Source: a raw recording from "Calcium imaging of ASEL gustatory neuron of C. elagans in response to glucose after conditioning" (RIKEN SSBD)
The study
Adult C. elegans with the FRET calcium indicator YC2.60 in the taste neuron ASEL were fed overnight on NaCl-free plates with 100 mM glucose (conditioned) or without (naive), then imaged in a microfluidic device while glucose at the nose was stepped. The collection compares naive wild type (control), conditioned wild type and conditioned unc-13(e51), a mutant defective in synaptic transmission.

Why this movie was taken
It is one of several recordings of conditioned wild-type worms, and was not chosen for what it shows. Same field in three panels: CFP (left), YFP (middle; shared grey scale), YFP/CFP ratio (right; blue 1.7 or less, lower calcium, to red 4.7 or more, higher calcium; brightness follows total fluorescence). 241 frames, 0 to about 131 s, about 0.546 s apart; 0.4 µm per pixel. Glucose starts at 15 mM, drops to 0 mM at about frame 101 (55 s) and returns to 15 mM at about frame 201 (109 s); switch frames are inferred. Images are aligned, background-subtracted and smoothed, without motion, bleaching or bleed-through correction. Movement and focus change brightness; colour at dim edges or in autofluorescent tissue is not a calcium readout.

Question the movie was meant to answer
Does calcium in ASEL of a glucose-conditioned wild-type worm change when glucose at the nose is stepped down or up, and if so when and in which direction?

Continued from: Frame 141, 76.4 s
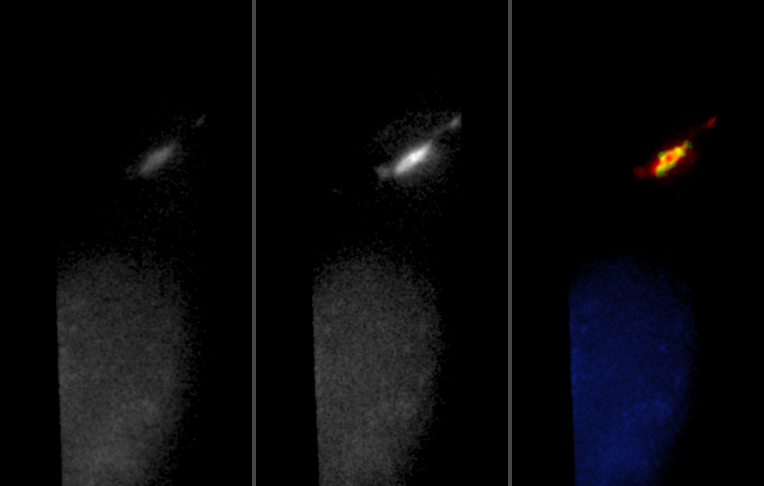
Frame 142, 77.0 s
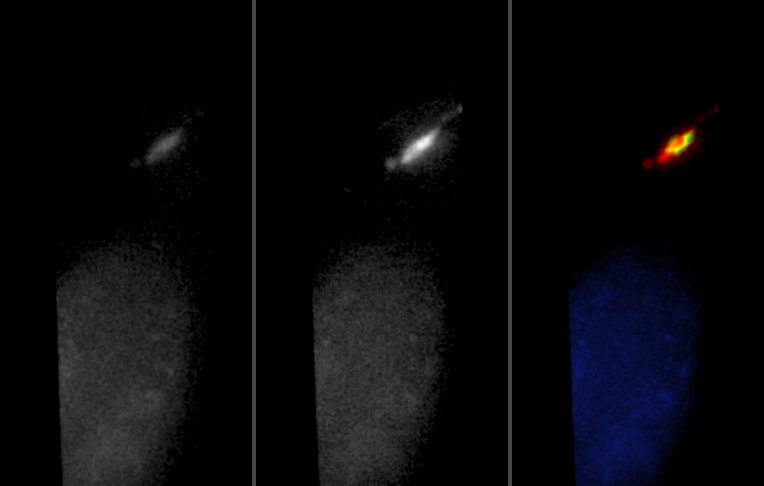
ASEL keeps its calcium at a mid-to-high level, so the decline from its large rise has paused, about 22 s after the inferred loss of glucose. The raised centre seen at 76.4 s is still there and slightly broader, so it was not confined to one frame. Two frames still cannot separate renewed calcium entry from flicker, and CFP and YFP keep nearly the same balance. Weak continuing entry, or slow calcium release from YC2.60, could each hold the signal up.

The clear change is a head movement, partly sideways and partly toward the nose, that carries cell body, dendrite and autofluorescent tissue together, probably through muscle contraction. The cell body's ratio is now higher at the axon-side end and lower at the dendrite end. A split along the cell that appears with the movement is better explained by channel mismatch than by a calcium gradient. The autofluorescent tissue keeps its low ratio, so a general channel shift is unlikely.

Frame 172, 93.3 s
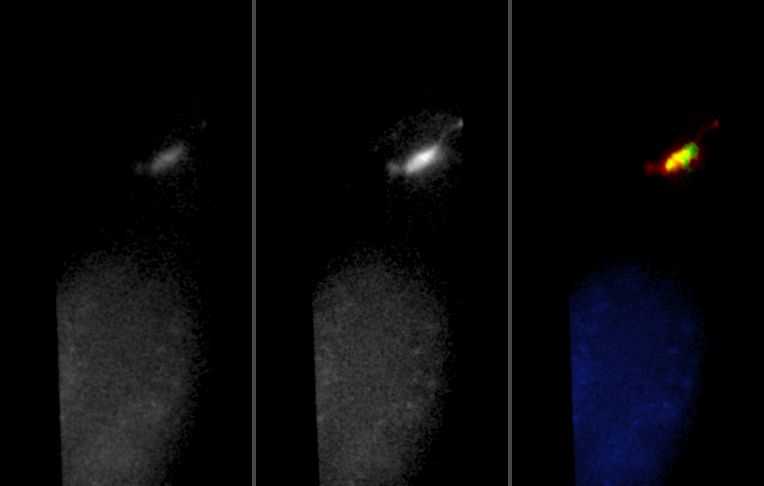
ASEL's calcium stays high while glucose is still absent, drifting slowly down after a modest secondary rise. The raised ratio seen at 76.4 and 77.0 s builds to about 4.5 at 78.6 s, spreading through the cell body, which makes weak renewed entry likelier than the flicker or channel mismatch considered then. The ratio drops to just under 4 by about 82 s, then declines more slowly, with small fluctuations, to about 3.75 at 90.6 s. That is still far above the early baseline. Entry has probably weakened without stopping while pumps remove calcium, with the indicator's unbinding perhaps smoothing the fall.

The autofluorescent tissue keeps its low ratio and the head shifts little during most of the fall, so a change in illumination or movement is a poor explanation. The slightly higher ratio at 93.3 s, about 4.0, comes after a small head shift and with a blurrier cell body, so it is not yet a new event.

A high plateau that sags slowly is also what ASEL shows in three other conditioned worms and a naive one while glucose is absent. The plateau here therefore fits a sustained, slowly adapting response to glucose removal better than a single spontaneous burst, despite its late start.

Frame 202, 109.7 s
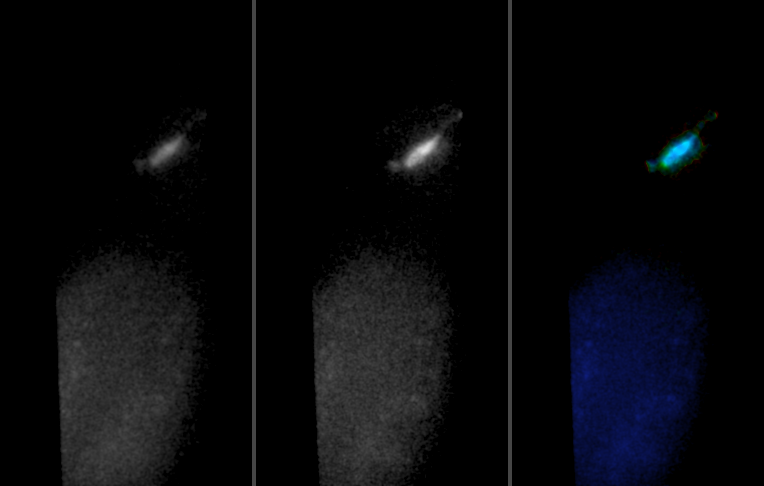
ASEL clears almost all of its raised calcium while glucose is still absent, so the slightly higher ratio at 93.3 s was not a new event. The cell-body ratio holds near 3.9 until about 94.5 s, falls quickly and evenly to about 2.5 by 102 s, then more slowly to about 2.2 by 106.5 s, back in the low part of its range, where it levels off. CFP brightens as YFP dims, the opposite changes expected when FRET drops, and the autofluorescent tissue keeps its low ratio. The dim process and polar spot fall too, making a neuron-wide decline likelier.

Calcium entry has probably shut down while pumps and exchangers clear the remainder; the indicator's unbinding may shape the slow tail. The fall begins about 14 s before the inferred return of glucose, and the head is nearly still as it starts. In three other conditioned worms and a naive one, ASEL stays high until about the return, so this early shutdown is this worm's own departure. Complete adaptation, loss of an excitatory input, an early fluid change at this nose or the end of a burst would each fit, and nothing here separates them.

The marginally higher ratio at 109.7 s accompanies a head shift and is within flicker, so no response to the return is visible yet. The low baseline should make a rise easy to see, but leaves little room to detect a fall.

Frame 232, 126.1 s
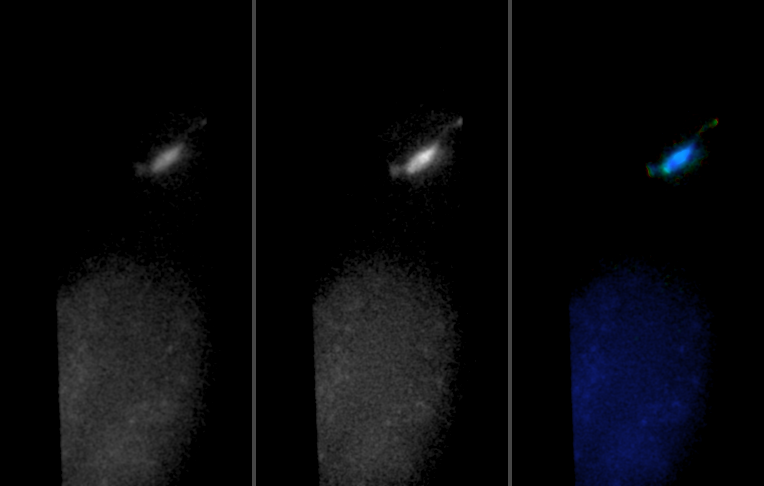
ASEL's calcium does not rise when glucose returns; it sinks to the lowest level seen in this movie. The ratio had levelled at 2.2 to 2.3 for about 3 s before the inferred return. It drops to about 2.1 by 110.8 s, then drifts down slowly to 1.95 to 2.0 around 119 to 125 s. The slight upturn at 126.1 s is within flicker.

Glucose return may suppress residual calcium entry, directly or through other neurons, which would fit a cell activated by glucose removal. In three other conditioned worms and a naive one, ASEL falls from a high plateau soon after the return, and in the conditioned ones it ends below its starting level, as here. But this ASEL had already lost nearly all its calcium, so the fall that can be tied to the return is small, and slow clearance could explain it. No spontaneous rise like those at 15 mM before the step appears.

The autofluorescent tissue keeps its low ratio. Both channels dim at first as the head shifts; CFP then brightens by about a sixth and YFP recovers, so YFP bleaching alone is a poor explanation, though focus may contribute. The higher ratios in the dim dendrite and axon-side end do not establish local calcium entry.

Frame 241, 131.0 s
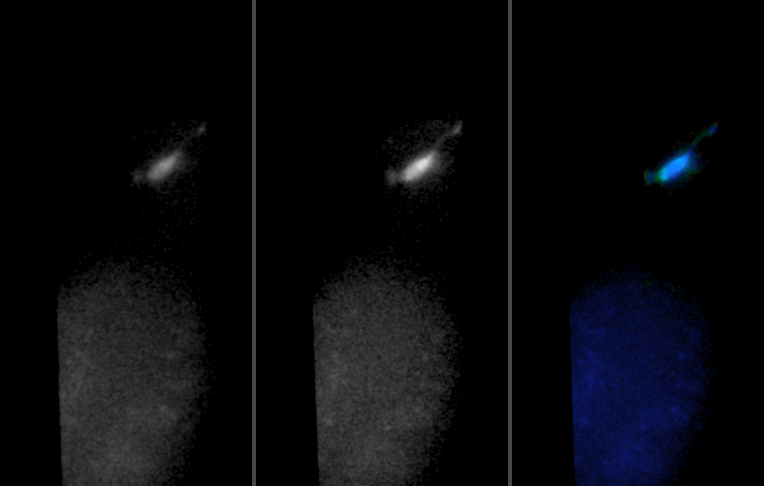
ASEL ends the recording with low calcium, about 22 s after the inferred return of glucose, and shows no large transient. The cell-body ratio does rise a little: from about 2.0 to 2.2 between 126.1 and 127.2 s. It holds there until 128.8 s, dips at 129.4 s, and is back to about 2.1 by 131.0 s. Because it lasts several frames this may be a weak calcium fluctuation, but it is far smaller than the rises before the glucose drop. A slow head drift begins with it and both channels look sharper at the end, so focus may contribute. The long decline has therefore levelled off, probably because clearance again balances a small resting entry.

Over the whole movie, ASEL's calcium was high for about 30 s of glucose absence. Other worms given the same protocol, conditioned and naive, show a jump at the same step, which supports glucose removal as the trigger. This worm differs in two ways: its largest rise came 11-12 s late, and it fell about 14 s before glucose returned. Spontaneous rises beforehand may have shifted the timing. Low calcium after the return fits suppression or simple clearance. Repeated trials, with the fluid switch itself recorded, are needed to tell a variable response from a variable stimulus.

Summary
ASEL sends a dendrite to the nose. In other work, rising salt opens its cGMP-gated TAX-2/TAX-4 channels and admits calcium, and EGL-19 channels amplify the depolarization (PMC6401061). YC2.60 reports calcium as a higher YFP/CFP ratio.

At 15 mM glucose, ASEL starts at low-to-moderate calcium (ratio about 2.3) but is not quiet. It rises to 2.8 by about 14 s and, without fully recovering, to 3.1 at 29.5 s, then sinks to 2.2 by 45 s. A third rise begins near 50 s, steepens from 53 s and peaks at 3.8 around 55 s, at the inferred glucose drop. Calcium then holds near 3.1 until 65.5 s, jumps to 4.6 by 67.2 s, and relaxes to a plateau sagging from about 4.2 to 3.75, with a secondary peak at 78.6 s. From about 94.5 s it falls, reaching 2.2 by 106.5 s, still without glucose. After the inferred return at 109 s it sinks slightly further, to about 2.0, and ends near 2.1.

Bouts of calcium entry followed by pumping probably explain these swings. CFP and YFP change in opposite directions in the main events, and the autofluorescent tissue keeps its low ratio throughout, arguing against movement or illumination as the cause.

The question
Step down: yes, calcium rises, most probably because of glucose removal, but the timing in this worm is irregular. The ratio is near 3.8 at the switch, 3.1 from 61 to 65.5 s, 4.6 by 67.2 s and 3.7 to 4.5 until about 94.5 s. In three other conditioned worms and one naive worm, ASEL jumps within about a second of the inferred switch and stays high until about the return. Here the last rise steepens 1 to 2 s before the switch, the largest jump comes 11 to 12 s after it, and the fall begins about 14 s early. This recording alone would not establish the cause.

Step up: no rise. Calcium was already low, so only a small further fall, from 2.3 to about 2.0, follows. The other worms fall clearly after the return, so suppression by glucose is plausible but barely testable here.

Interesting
1. ASEL fluctuates at constant 15 mM glucose. Before the step its ratio varies by about 10% here and 7 to 14% in three other conditioned worms, against about 3% in one naive worm. Conditioning may make the neuron excitable, or head movement and network input may contribute. Confidence is high for the fluctuations, low for the link to conditioning. Test: long constant-glucose recordings in more naive, conditioned and unc-13 worms, with head motion tracked.

2. The high-calcium plateau starts late and ends before glucose returns, unlike in the other wild-type worms examined. This could mean variable fluid exchange, a prior spontaneous rise that altered the response, or faster adaptation. In one unc-13 worm ASEL also jumps at the switch, but as repeated transients, so synaptic release through UNC-13 may not be needed to start the response but may help sustain it. Confidence is high for the time course, low for the cause. Test: dye-timed and repeated steps in the same worm, mock switches and osmolarity-matched fluid.

3. The axon-side spot follows the cell body's ratio through the whole movie, and the dim dendrite follows it loosely. Calcium may change throughout the neuron, as in the sister cell ASER's salt responses (PMC5224993), perhaps by spread of depolarization. Confidence is moderate for the spot, low for the dendrite, which is dim and often at the edge of the field. Test: faster, brighter imaging of the processes, with a calcium-insensitive FRET control.

